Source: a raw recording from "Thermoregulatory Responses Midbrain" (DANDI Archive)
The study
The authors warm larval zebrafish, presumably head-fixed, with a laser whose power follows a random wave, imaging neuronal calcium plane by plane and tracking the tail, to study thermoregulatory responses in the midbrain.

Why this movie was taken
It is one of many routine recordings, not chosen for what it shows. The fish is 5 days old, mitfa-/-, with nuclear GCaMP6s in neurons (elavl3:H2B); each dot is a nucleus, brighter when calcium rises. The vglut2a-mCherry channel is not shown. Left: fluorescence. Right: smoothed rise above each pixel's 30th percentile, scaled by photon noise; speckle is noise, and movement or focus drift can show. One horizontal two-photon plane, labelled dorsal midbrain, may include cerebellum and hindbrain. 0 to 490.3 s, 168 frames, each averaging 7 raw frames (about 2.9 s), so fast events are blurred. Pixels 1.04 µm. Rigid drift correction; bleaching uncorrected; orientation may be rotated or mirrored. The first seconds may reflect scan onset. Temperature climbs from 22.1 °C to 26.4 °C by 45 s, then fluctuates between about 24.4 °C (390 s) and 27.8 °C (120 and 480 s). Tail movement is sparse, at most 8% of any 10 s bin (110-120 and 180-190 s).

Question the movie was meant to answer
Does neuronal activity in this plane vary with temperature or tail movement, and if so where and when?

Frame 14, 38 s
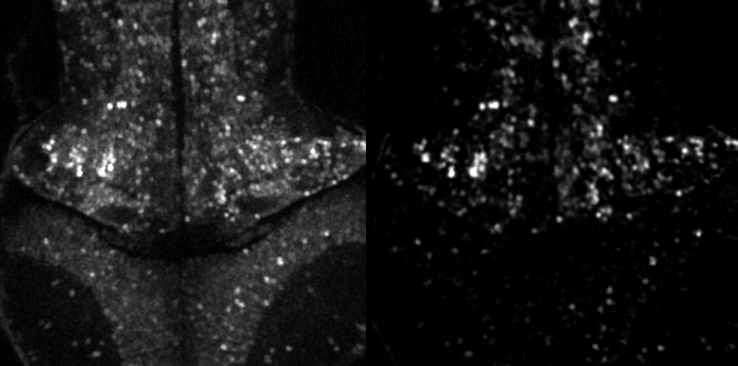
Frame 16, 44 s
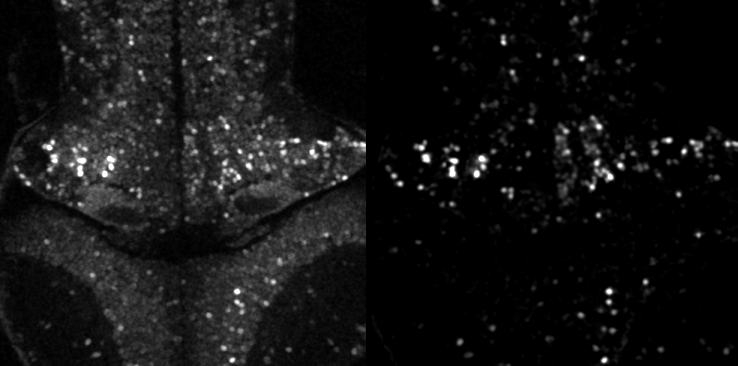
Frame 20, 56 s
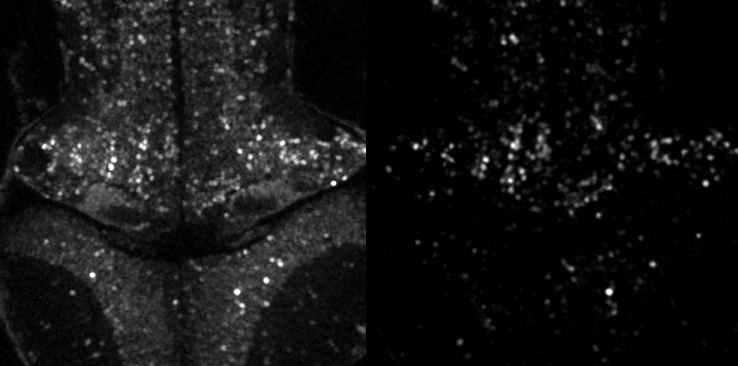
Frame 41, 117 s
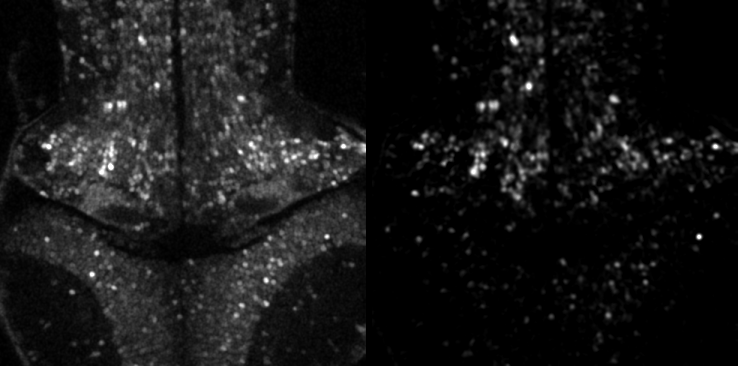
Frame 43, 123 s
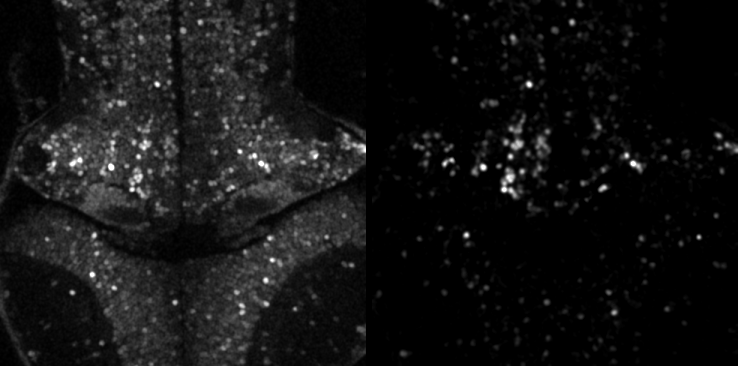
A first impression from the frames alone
Tailward hindbrain cells change side from burst to burst and match the column side. Seen: at 68, 97, 117, 276 and 481 s the brightest tailward cell is on the short row's side of the midline. At 41 and 188 s, and most strongly at 352 s, a bright near-midline file lies on the other side. In each of these bursts the columns that outlast it are on the same side as the stronger tailward cells (row's side after 69, 97, 117, 276 and 484 s; opposite after 38, 188 and 352 s). The short row itself is active in all of them. The notes describe individual tailward cells but not this match. Inference: the burst may have a side-independent part (the row) and a direction-specific tailward part fed by the same-side columns. That would fit a descending turn command, although cell identity is unknown.

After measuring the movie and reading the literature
A few hindbrain cells burst with same-side columns
In a larval zebrafish hindbrain, a small set of cells nearer the tail fires in bursts mainly when the alternating front columns on the same side are active, as expected from the fish's already known left-right turning circuit.

The decisive tests, signed tail bend and spinal backfill, cannot be run here, so "turn command" remains inference. What can be seen is this. Two sets of cell columns in the anterior hindbrain alternate between sides, and a small set of cells nearer the tail bursts with the columns of its own side.

I detected tailward bursts without regard to side and compared sides with the columns 2-4 frames later. They agreed in 10 of the 11 strongest bursts and 11 of all 14; the eight bursts named by the first reader all agree, one barely. Without movement-smeared frames it is 9 or 10 of 11. Rotating the order of column sides never gave more than 8.

The effect belongs to few cells. Of 63 active tailward nuclei, 13 sort bursts strictly, 12 by their own side and 1 by the other. Without these 13 the match disappears (6 of 11, r = -0.11), so "the tailward hindbrain changes side" is too wide. The sorters themselves are clear: one right-hand nucleus rises three- to six-fold in 3 of 3 right bursts and at most half in 8 left ones. Drift, smear or scattered light do not easily make that. The short row fires in both kinds of burst, weakly at 53 s, and has a mirror partner, so it is bilateral.

Both other fish with antiphase columns in plane show the same-side relation over the whole strip, but it depends on band, and in fish 36 on column boundary; peak matching there is at chance (10 of 20), and I drew boundaries after seeing a map. Fish 3 and 10 show nothing. Fish 18, a ventral plane without identified columns, shows the opposite sign, unexplained.

The best reading is the known turning circuit. Dunn and colleagues reported ipsilateral turn tuning in the anterior turning region, in rhombomeres 4-6 and near reticulospinal cells, with the anterior region slower. Huang and colleagues found spinal projection neurons selective for ipsilateral turns. The source paper maps swim-start and direction neurons. Only the setting, fluctuating heat, is left as new.

That columns feed the tailward cells is not supported. The relation is strongest with columns one frame later, columns before a burst agreed with its side in 6 of 9, and some asymmetry persists in quiet frames. Shared input fits at least as well, and 2.9 s frames cannot settle the order.

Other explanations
1. Common input or efference copy, without columns driving tailward cells: fits equally or better given the lag; about 60% as the account of flow, a question within the main explanation. 2. Movement smear: frames 41 and 121 are smeared, but 9-10 of 11 match without smear frames and drift is under 0.15 px; under 5%. 3. Neuropil or scatter: the annulus background carries the asymmetry too (r = 0.32-0.57), but local subtraction leaves it and single cells are silent in opposite bursts; under 5% as whole cause. 4. Sided thermal response: both sides burst at similar temperature (188 s right 25.9 C, 68 s left 26.0 C), but only 3 right bursts; about 5%. 5. Chance or a few idiosyncratic cells: 12 of 13 sorters on the own side, p = 0.006 by permutation that ignores serial order, two other fish boundary-dependent; about 5%.

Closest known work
Nearest: PMC4841782 (Dunn 2016; opened, passages): ipsilateral turn tuning in ARTR (rh2-3), diffusely in Rh4-6 and near the reticulospinal system; ARTR slower than Rh4-6 and vSPNs; medial ARTR neurites near RoV3/RoM3; swim-amplitude cells distinct from direction cells. Same: position, same-side pairing, relative speed, bilateral plus directional parts. Differs: fictive swimming with decoded direction, no heat stimulus. Left as new: only that the pairing is visible in a fluctuating-heat recording. PMC3752323 (Huang 2013; opened, passages): vSPNs ipsilaterally turn-selective, some MiV1 weakly biased; differs: labelled spinal projection neurons and ablation. PMC7618495 (opened, passages): reticulospinal modules and laterality; differs: visual and water-puff stimuli. PMC10171858 (opened, passages): ARTR antiphase persistence depends on water temperature; differs: ARTR only in passages read. PMC10310322 (opened, passages): source paper.

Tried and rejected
Against the reading: removal of 13 sorting cells abolishes the match (r = -0.11, 6/11); weak bursts match 1/3; most tailward band not above the shift maximum in the main movie; columns lag rather than lead; pre-burst prediction 6 of 9; fish 18 has opposite sign; fish 36 peak match 10/20. For it: smear frames removed, gamma reversed, annulus subtraction, circular shifts, label rotation, detrending. Temperature against side: no evident relation. Tile maps in fish 3 and 18 showed no clear columns. Image origin: I measured the left fluorescence panel, a single optical plane with no projection, so overlapping depths are not the cause. Averaging 7 frames blurs timing (hence order is unsafe) but should not create side selectivity. Display clipping of the brightest nuclei was not tested; it would compress, not create, differences. Compression of the AVI was not tested.

